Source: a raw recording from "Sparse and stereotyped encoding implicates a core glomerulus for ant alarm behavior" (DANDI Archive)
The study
The authors image odour-evoked calcium signals in the antennal lobe, the brain's first smell centre, of living transgenic clonal raider ants (Ooceraea biroi). They ask how alarm pheromones are represented across glomeruli, and how alike this is between individuals.

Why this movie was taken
It is one of many recordings of alarm pheromones, general odorants or paraffin oil (control), from the unilateral alarm pheromone set. The worker (98-104 days adult) received 0.75% 4-methyl-3-heptanone from 2.3 to 7.3 s. Olfactory sensory neurons express GCaMP6s (ObirOrco-QF2, 15xQUAS-GCaMP6s; brighter when calcium rises); their axons end in the glomeruli. Right antennal lobe, two-photon; up is lateral, right is anterior, but the picture may be rotated or mirrored. Left panel: fluorescence. Right panel: rise over the first two volumes, black (0% or less) to white (+150%); falls are not shown, and movement or depth drift can give speckle, patches or bright edges. Each frame is a maximum projection of 8 of 33 planes (35-140 µm deep, 15 µm apart), so depth is lost. Sideways shifts were corrected per plane; bleaching was not. 40 frames, about 1.2 s apart, 0 to 47.18 s; 0.385 µm per pixel.

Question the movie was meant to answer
Does fluorescence in the antennal lobe change around the odour, and if so where, when and for how long?

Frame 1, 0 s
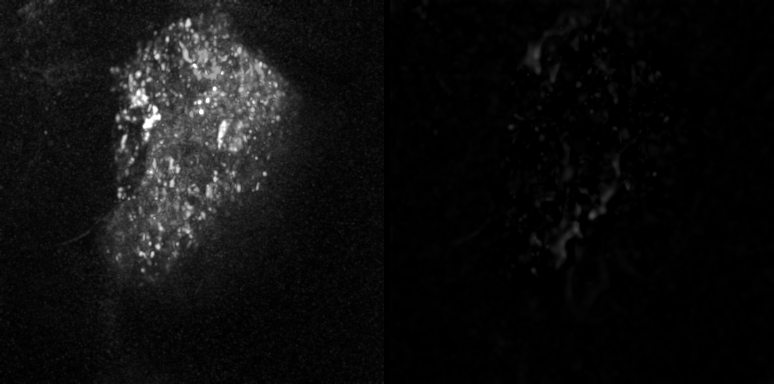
We are looking at the ant's first smell relay. Olfactory sensory neurons in the antenna send axons into the antennal lobe, where, as known from insects generally, neurons using the same odorant receptor converge on the same glomerulus. An odour that activates their receptor-Orco channels makes them fire. Spikes open calcium channels in the axon terminals, and the calcium triggers transmitter release onto projection neurons and local interneurons. GCaMP6s sits in the sensory neurons, so it reports this input rather than the output of the lobe. At 2.3 s the antenna will meet 4-methyl-3-heptanone, an alarm pheromone, and the test is which glomeruli receive input, and for how long.

For now the lobe is at rest. The terminals already glow in a dense, patchy neuropil packed with bright spots, which probably reflects uneven axon density, reporter level and resting calcium, perhaps with some autofluorescent granules; brightness alone does not mark active glomeruli. The rise map holds only faint specks and streaks, several along the lobe's edges and none filling a glomerulus. Because this volume is itself part of the baseline, these are best read as noise, slight motion or small spontaneous fluctuations, not an odour response.

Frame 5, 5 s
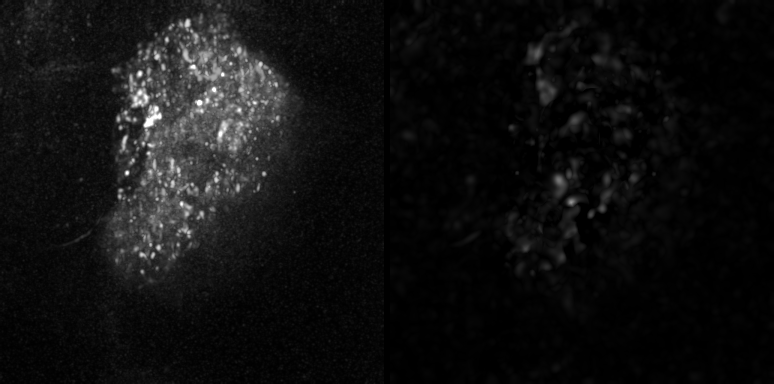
About 2.5 s into the pheromone, sensory axons converging on a few small sites are probably starting to load with calcium. One compact site near the middle of the lobe, at background level up to 2 s, shows a weak GCaMP6s rise at 4 s and about 50% by 5 s, among the strongest in the lobe; a smaller patch just medial to it stands out too. A second site, near the posterior-lateral edge, appears in this volume at 25-30%. It is an oval of about 10 by 7 µm with a brighter rim, plausible for one of the lobe's roughly 500 glomeruli (PMC11265976). Both sites start one to two volumes after the valve opens, as odour travel and sensor rise would predict. Whether they last will matter.

Other weak rises are scattered through the lobe and change place from volume to volume. The streaks along the opposite, anteromedial edge were already there at 0 s, faded at 1 s and returned, which fits small tissue movement better than firing. A faint patch in mid-lobe reached its full strength at 2 s, almost as the valve opened and probably too soon for the odour. An elongated bright body mid-lobe also dims and changes outline, hinting at a slight depth shift.

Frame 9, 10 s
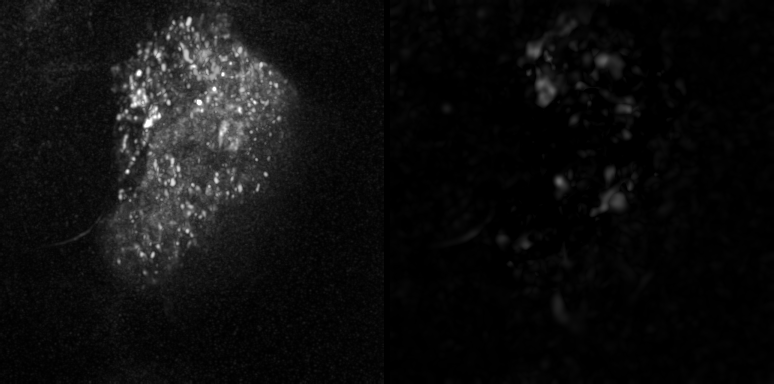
Sensory axons at two sites now show rises timed to the odour. The oval patch near the posterior-lateral edge builds to about 50% at 8 s, just after the valve closes, and eases to 37% by 10 s without changing its outline or brighter rim. Terminals of one glomerulus taking in calcium while they fire, then clearing it slowly, would look like this.

The GCaMP6s rise at the compact site climbs in every volume, from 50% at 5 s to about 140% at 8 s, then drops to 38% at 10 s, still several times its level before the odour. Calcium probably accumulated there too, but its size is less certain. The last jump came with weak rises all over the lobe, and these vanish at 10 s, when the bright spots again look more like those at the start. Movement probably inflated the 8 s peak and sharpened the fall. The oval patch hardly takes part in that collapse, so drift explains it poorly.

The small patch just medial to the compact site disappears at 10 s. A streak at the anteromedial edge was already present before the odour, and a rounded patch beside it, visible at 8 s, stays. The mid-lobe candidate has weakened since 6 s. Most of the lobe shows no strong recruitment.

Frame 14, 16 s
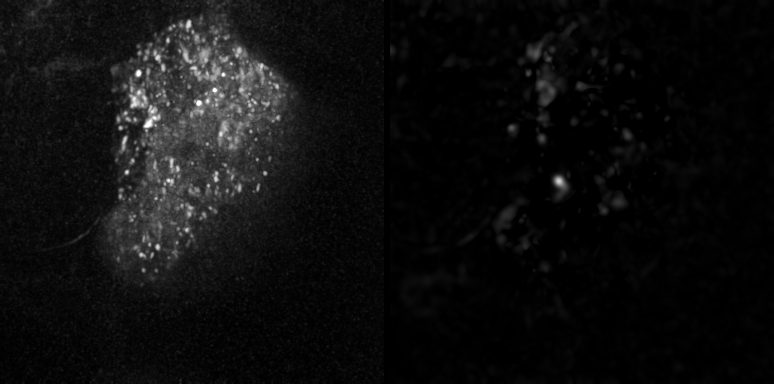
Sensory terminals at both odour-timed sites still hold a raised GCaMP6s signal, more than 8 s after the valve closed. The oval posterior-lateral patch keeps its shape and declines only slowly, staying near 25-35% in every volume from 11 to 16 s. So gradual a fade fits calcium lingering after the odour; in flies too, receptor-neuron axon calcium can outlast an odour (PMC5960692).

The compact site is more erratic: about 75-90% at 11, 12 and 13 s, 28% at 15 s and strong again at 16 s. The dip, like that at 10 s, comes when the lobe's bright spots most resemble their arrangement before the odour, so displacement probably adds to the bright volumes. In both dips the site keeps about 30-40%, against about 5% before the odour, which favours some calcium still raised there through lingering odour or continued firing. This replaces my reading of the 10 s fall as mainly clearance or loss of the site from view.

Elsewhere, a chain of patches medial to the compact site flares at 12 s. Fainter rises lay there at 0, 2, 7 and 8 s, some before the odour, so it probably marks a recurring tissue position. The rounded anterior patch comes and goes and is not convincing input.

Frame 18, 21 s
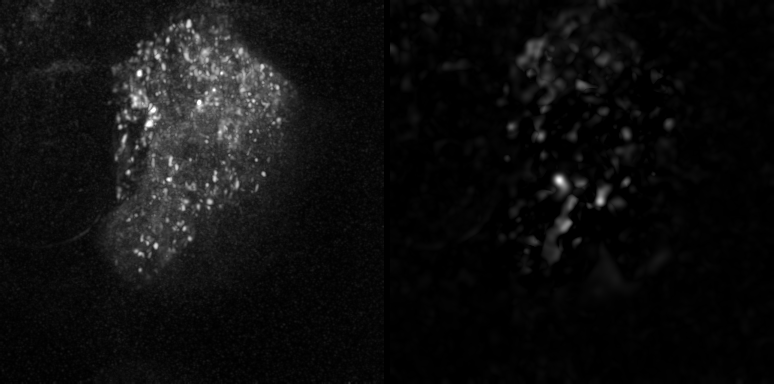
The two odour-timed groups of sensory terminals now part company, about 13 s after the valve closed. The oval posterior-lateral patch fades from about 25% at 17 s to 10% at 19 s and is little higher at 21 s, as calcium slowly returning to rest would do. The terminals at the compact site keep a raised GCaMP6s signal, peaking at 17 s, easing at 18 and 19 s and brightening again at 21 s. Continued firing driven by lingering odour or slow receptor shut-off could keep calcium entering there; sensor decay alone should not last this long. A lasting depth offset is still possible.

A patch on the anterior side is raised from 18 s and brightest at 19 to 21 s. It lies where a streak showed before the odour and at 7, 8 and 12 s, so movement or spontaneous input fits better than a delayed pheromone response. A spot lateral to the compact site flares at 17 s and is almost gone one volume later.

At 21 s weak rises spread through the lobe and the chain medial to the compact site reappears, with the bright spots arranged much as at 12 s. The elongated mid-lobe body dims in the same volume, so tissue movement probably explains this better than new glomerular recruitment.

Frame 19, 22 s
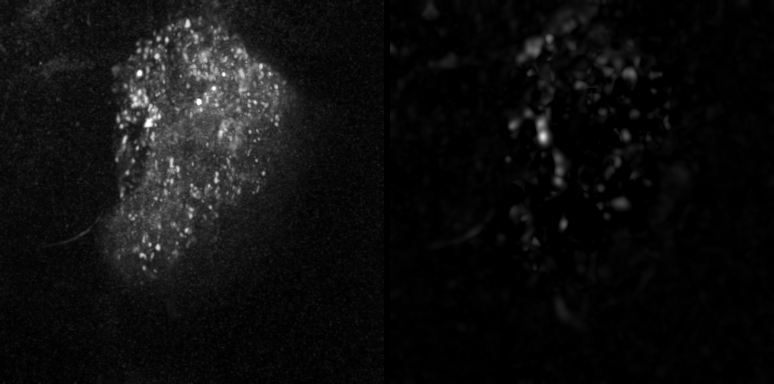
Tissue movement, rather than a new wave of sensory input, best explains this interval, now about 15 s after the valve closed. The terminals at the compact site lose more than half of their GCaMP6s rise in a single volume, leaving a dimmer patch at the same place. Meanwhile the chain medial to it vanishes, the anterior patch nearly disappears, and a spot farther lateral becomes the brightest in the lobe, joined to a new string of patches. That spot had already flared for one volume at 17 s and was weakly raised at 21 s, so it is not newly recruited.

In the raw fluorescence, bright spots appear and disappear across the lobe, and a thin curved fibre outside it enters the rise map. A structure outside the glomeruli changing in step with them points to a depth shift.

The compact site's calcium may still be raised, but this dimming cannot be read as the axons falling silent, nor the lateral spot as recruitment, unless each persists once the tissue settles. The oval posterior-lateral patch is now faint, continuing its slow fade.

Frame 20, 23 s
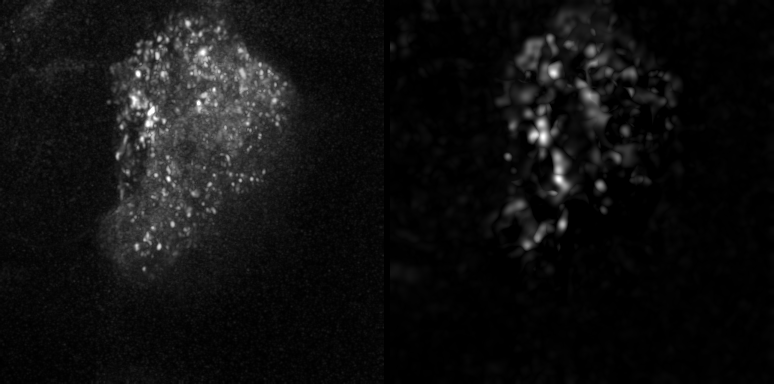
The tissue is still moving, about 16 s after the valve closed, and the widespread new rises are better explained by different terminals entering the sampled depths than by a late wave of input. In one volume, weak rises spread across much of the lateral lobe as irregular, branching patches rather than filled glomeruli. At the same time the elongated mid-lobe body is lost into diffuse neuropil, many bright spots are swapped for others, and the fibre outside the lobe disappears. Real input would brighten terminals without removing these structures.

The lateral spot and its string keep their places and brighten, now with a neighbour beside the spot. They outlast the fibre, so my 22 s argument from that shared timing is weaker. Sensory axons there may be firing spontaneously, but since the lobe has not returned to its earlier depth, a lasting offset is equally possible. With so much rearranged, calcium at the compact site cannot be judged safely here.

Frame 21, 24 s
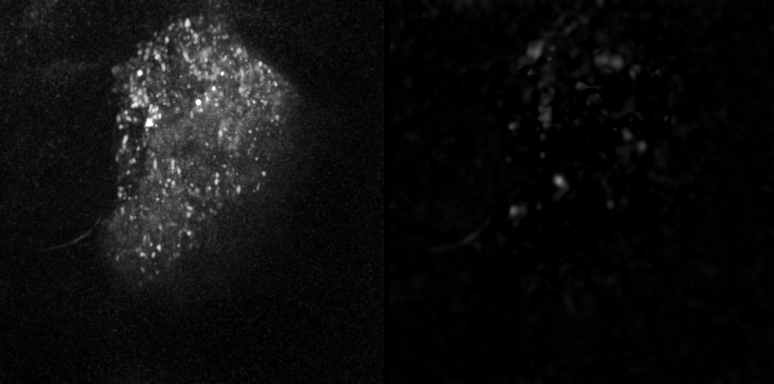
The lobe has probably swung back toward an earlier depth, taking most of the apparent rises with it, about 17 s after the valve closed. The lateral spot, its neighbour and the branching patches collapse together within one volume, leaving only a faint string. Terminals clearing calcium would not be expected to do this in step, and GCaMP6s usually fades more slowly. Bright spots are exchanged across the lobe again and the fibre outside it reappears, so the lateral rises at 23 s now look much less like spontaneous firing.

Against the quieter background, a small rounded patch at what appears to be the compact site is the strongest rise left, though dimmer than in the last volume. Sensory axons there may still hold raised calcium, from continued firing or lingering odour. The fibre also shows in the rise map, however, so the tissue has not fully regained its baseline position, and a depth offset could still contribute. A second small patch nearer the lobe's edge remains ambiguous for the same reason.

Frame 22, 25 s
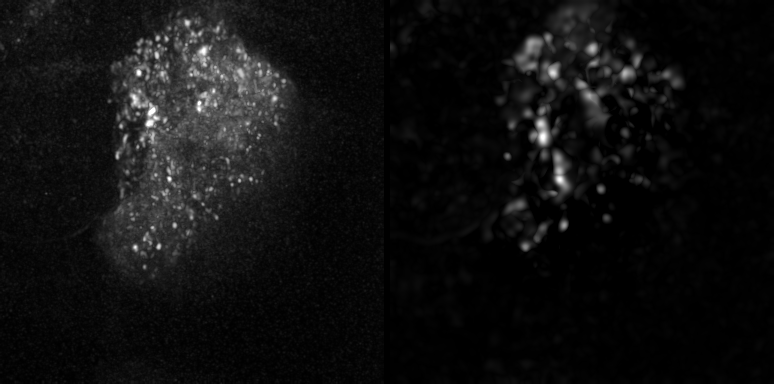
The lobe has moved again, about 18 s after the valve closed, apparently back to the position it held at 23 s, so the return toward baseline depth I inferred at 24 s lasted only one volume. The same spots, arcs and streaks reappear across the lateral and middle lobe, rather than filled glomeruli, and the bright spots in the neuropil resemble those at 23 s far more than those at 24 s. The fibre outside the lobe fades to a faint arc, and a hazy rise appears beyond the lobe's lateral edge. A new wave of sensory input would not explain changes outside the glomeruli, so the same off-baseline terminals have probably re-entered the sampled depths.

The patch at what appears to be the compact site keeps its place and brightens. It again joins an elongated chain on its lateral side, as it did at 23 s, leading toward the equally bright lateral spot. Its axons may still hold raised calcium, since the site has outlasted several shifts. This volume's extra brightness, shared with so many structures, cannot be credited to renewed firing.

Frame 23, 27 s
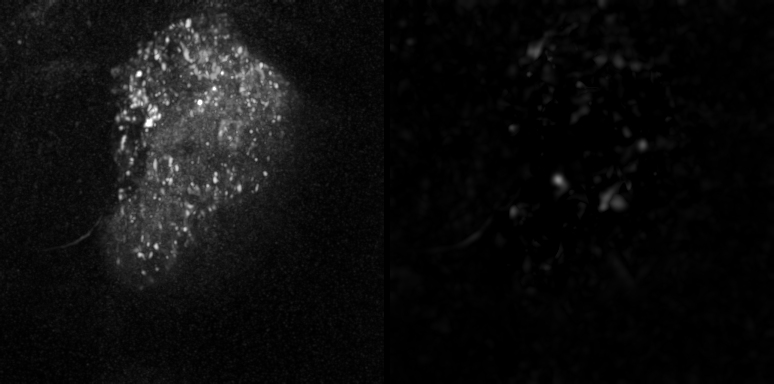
The lobe has probably swung back to a depth close to that at 24 s, about 19 s after the valve closed, and most of the rises at 25 s have gone with the shift. The spots, arcs and streaks across the lateral and middle lobe collapse together, including the bright lateral spot, while the fibre outside the lobe sharpens again. Such a synchronous loss across the lobe fits terminals leaving the sampled depths better than axons all falling silent.

The sensory terminals at what appears to be the compact site remain the strongest rise. The patch keeps its place, dimmer and stripped of its lateral chain, so that chain was probably motion. Its survival in both tissue positions modestly favours calcium still raised there, through lingering odour or continued firing. But the fibre again enters the rise map, so baseline depth has not been restored and an offset could still contribute. The oval posterior-lateral patch has by now sunk to its level before the odour.

A fainter pair of patches, one streaked and one rounded, returns anterior to it, where a similar pair stood at 10 s. That recurrence points to tissue position rather than new input.

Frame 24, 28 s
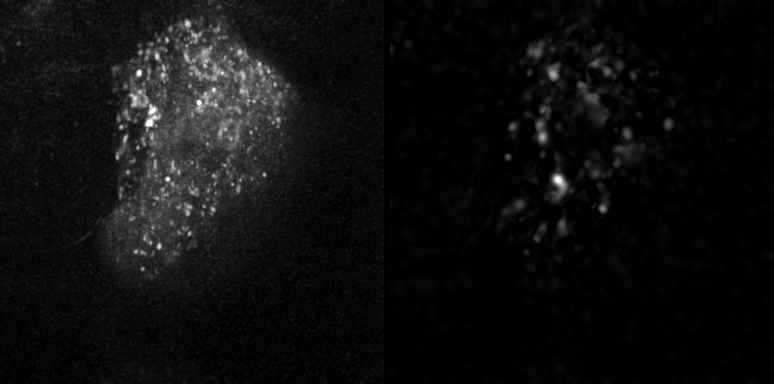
The lobe has probably shifted again, about 20 s after the valve closed, bringing different sensory terminals into the sampled depths. Weak rises return together across the lateral and middle lobe, including a string of spots lateral to the compact site and a diffuse patch in mid-lobe. Bright spots in the neuropil are exchanged, and the fibre outside the lobe fades. Of the pair of patches anterior to the compact site at 27 s, the rounded one has gone and the streaked one has shrunk to a small spot in the same place, as a change of depth would make them, so neither is convincing new input.

The terminals at the compact site keep their place and brighten strongly, as a curved patch whose faint tail was already present at 27 s. Calcium there may still be raised, but the site was dim at 22, 24 and 27 s, when the fibre was clear, and bright at 25 and 28 s, when it faded. Its strength therefore seems to follow tissue position, so this brightening is not good evidence of renewed firing.

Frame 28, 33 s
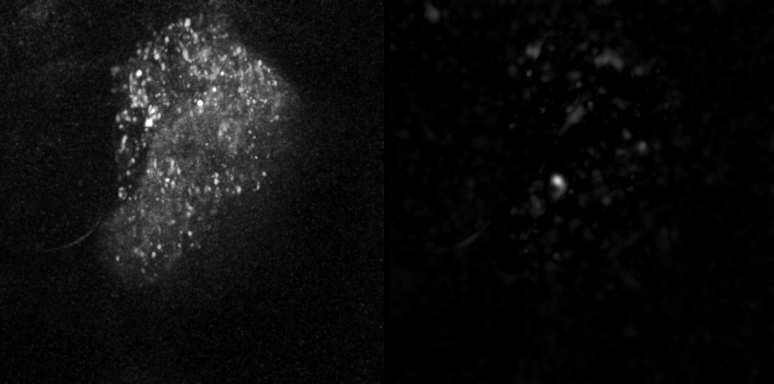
The sensory terminals at the compact site still show a strong GCaMP6s rise about 25 s after the valve closed, now without most of the surrounding rises. The site stays bright through 30 s, dims sharply at 31 s as a chain below it and a spot anterior to it flare, then rebounds by 33 s while those rises disappear. So brief a dip, shared with its surroundings, fits tissue movement better than axons falling silent and restarting. Similar chains at 12 and 21 s suggest a recurring shift.

The string lateral to the site holds until 31 s, then collapses as the fibre outside the lobe sharpens, so it was probably depth-dependent. The compact site is bright with the fibre clear, so my 28 s link between its strength and tissue position was too simple. This favours calcium still raised there, probably through lingering odour or continued firing, but the fibre's own rise shows an offset remains. A faint mid-lobe streak, seen only at 33 s, is not convincing input.

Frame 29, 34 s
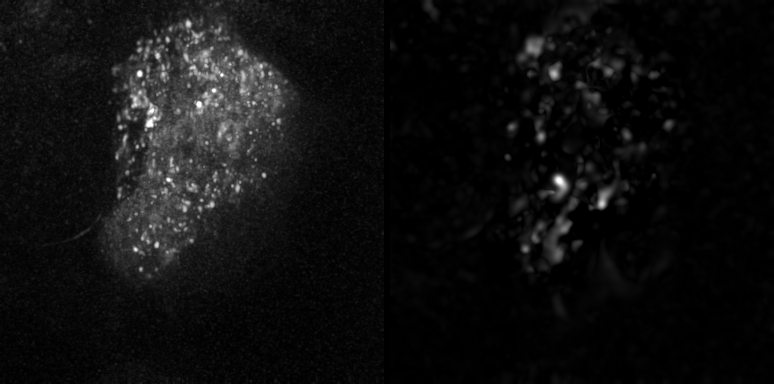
The lobe has probably shifted again, about 27 s after the valve closed, bringing other sensory terminals into the sampled depths. Within one volume the chain below the compact site returns, a streaked spot flares anterior to it, and scattered patches appear across the lateral lobe, while bright spots in the neuropil are exchanged. Faint hazy rises also appear beyond the lobe's edge, where glomerular input cannot explain them. The chain and anterior spot resemble those at 31 s, which supports a recurring displacement over late recruitment. The mid-lobe streak from 33 s has lost its shape, so it was not sustained input.

The terminals at the compact site stay in place, slightly brighter and with the same curved tail. Because the chain returns without the site dimming, the 31 s dip cannot be explained simply by the shift that reveals the chain. Calcium there probably remains raised, through lingering odour or continued firing, but the small brightening is not evidence of renewed firing.

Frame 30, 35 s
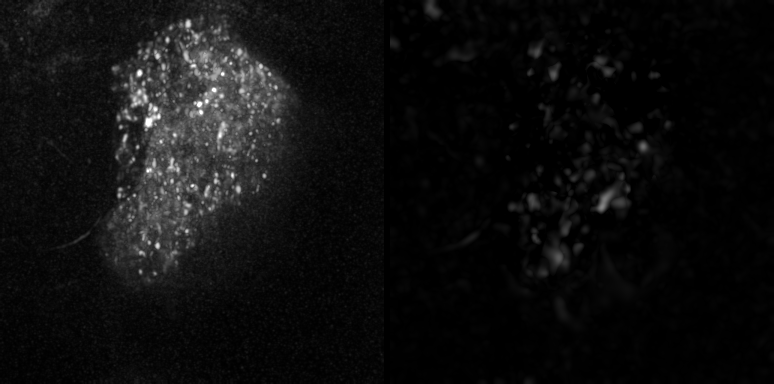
The terminals at the compact site lose their GCaMP6s rise within one volume, about 28 s after the valve closed, and for the first time leave no clear remnant. Calcium may have fallen, but going from the strongest rise in the lobe to nearly none in 1.2 s is abrupt for GCaMP6s. The lobe also moves in the same volume: the elongated mid-lobe body reappears, bright spots are exchanged, and the fibre outside the lobe strengthens in the rise map. These terminals have probably left the sampled depths.

My 34 s inference of sustained calcium now looks less secure, because a site that displacement can erase could also have been made to look raised by displacement. Its return or absence in later volumes matters.

The anterior streaked spot persists, dimmer, while the chain below breaks up and a small rounded spot brightens nearer the anterior edge. With the tissue still shifting, neither spot is convincing new input.

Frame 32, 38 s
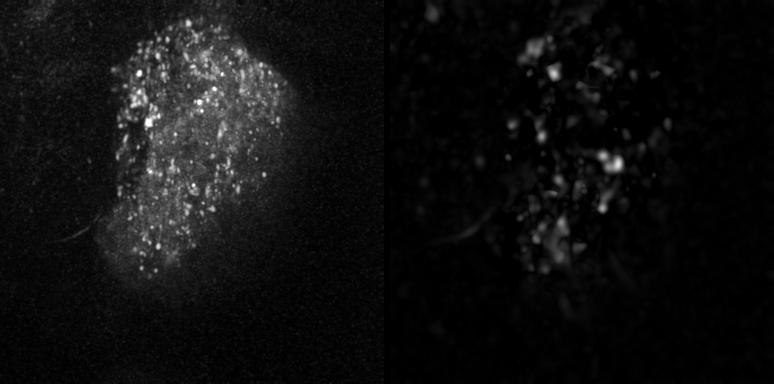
The lobe is probably still shifting about 30 s after the valve closed. The sensory terminals at what appears to be the compact site regain a bright, curved GCaMP6s rise at 36 s, then dim to a weak patch by 38 s. Their return shows that the loss at 35 s was not a lasting return to rest. Such rapid reversals fit movement through the sampled depths better than axons repeatedly firing and falling silent, so sustained calcium there remains unproven.

A brighter, double-lobed cluster appears just lateral to the anterior streaked spot at 36 s and persists at 38 s. Spontaneous input could explain it, but it arises with scattered rises elsewhere, including a faint spot outside the lobe, and so late that a direct pheromone response is unlikely.

By 38 s, rises have strengthened in the lateral lobe, the anterior-edge spot from 35 s has almost gone, and the fibre has become more diffuse in the rise map. This mixed exchange again favours displacement over a new wave of input.

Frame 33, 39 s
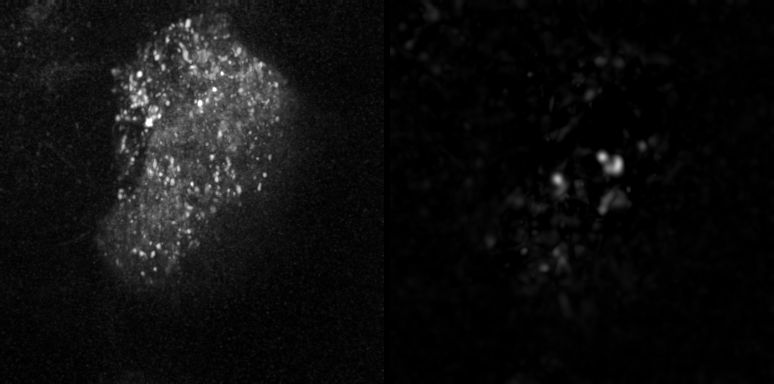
The terminals at the compact site regain a strong GCaMP6s rise with the curved tail, about 31 s after the valve closed, while most surrounding rises collapse within the same volume. The spots in the lateral lobe, the patches in the medial lobe and the fibre's rise all fade together. So synchronous a loss fits another depth shift, as does the renewed exchange of bright spots in the neuropil. Because the fibre's rise has faded, the lobe may be nearer its baseline depth, though this is not proof.

If so, the rebound modestly favours calcium still raised at this site, but its speed fits terminals returning to the sampled depths better than renewed firing.

The double-lobed anterior cluster barely changes in place, shape or brightness through the shift, which makes spontaneous input there more plausible than I judged at 38 s. Its late onset still argues against a direct pheromone response. The anterior streaked spot dims as the diffuse, rounded patch beside it returns. That partner was also seen at 10, 27 and 36 s, so it is a recurring feature of tissue position rather than new input.

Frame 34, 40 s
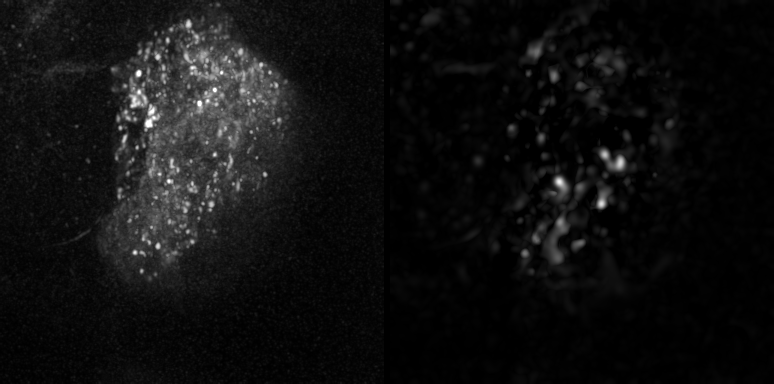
The lobe has probably shifted again, about 33 s after the valve closed, so any approach to baseline depth at 39 s lasted a single volume. Weak rises return together across the lateral lobe, and the chain below the compact site reappears, much as at 34 s. Fibres outside the lobe sharpen and enter the rise map, while bright spots in the neuropil are exchanged. New sensory input would not reveal fibres outside the glomeruli, so late recruitment is unlikely.

The terminals at the compact site and the double-lobed anterior cluster keep their place and shape, the first slightly brighter. Both surviving opposite shifts modestly favours calcium raised in these axons, probably from lingering odour or continued firing at the compact site and spontaneous input at the late-starting cluster. A lasting offset is not excluded.

The anterior streaked spot sharpens and brightens as the diffuse patch beside it mostly disappears, so that patch was probably not sustained input.

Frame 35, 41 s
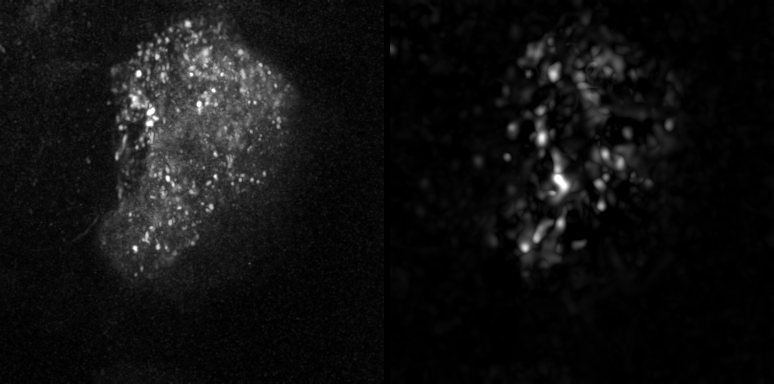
The lobe has probably shifted yet again, about 34 s after the valve closed, exposing a different set of sensory terminals. Weak rises strengthen together across the lateral and middle lobe, the string lateral to the compact site returns, and the chain medial to it is rearranged. Meanwhile the fibres outside the lobe fade from the rise map and bright spots in the neuropil are exchanged. The bright spots now resemble those at 23 and 25 s, so this looks like displacement to a recurring position rather than a late wave of input.

The terminals at the compact site brighten strongly in place and gain an extension on their lateral side, where the chain stood that merged with them at 23 and 25 s and then vanished. Calcium there may still be raised, but this brightening is not evidence of renewed firing.

The double-lobed anterior cluster shrinks somewhat, one of its lobes dimming by about a quarter while the other holds, and the streaked spot breaks into smaller spots. A cluster that changes so little when the rest of the lobe is rearranged is harder to explain by depth alone, so spontaneous input there remains plausible.

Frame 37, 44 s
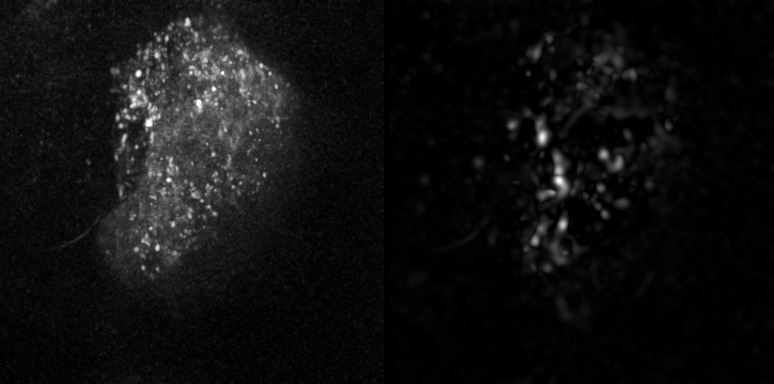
The lobe has probably moved again by 44 s, about 36 s after the valve closed, taking some sensory terminals out of the sampled depths. Little changes at 42 s, but in the next volume the weak rises across the lateral lobe fade together, while the fibre outside the lobe sharpens and enters the rise map. A thin mid-lobe streak like that at 33 s, again with the fibre clear, also points to a recurring position rather than new input.

The terminals at the compact site keep their place, dimming moderately by 44 s. Their lateral extension strengthens at 42 s and falls by nearly half at 44 s without vanishing, as the spot lateral to it dims only slightly. The extension lies where the chain appeared at 23 and 25 s, so its longer stay now may only mean that the lobe has not fully left that position. Calcium may be raised at the compact site, through lingering odour or continued firing, but a lasting offset could look the same.

The double-lobed anterior cluster persists without regaining strength, its bright area still shrinking slowly. That gradual decline would suit a fading calcium rise, but it does not prove one.

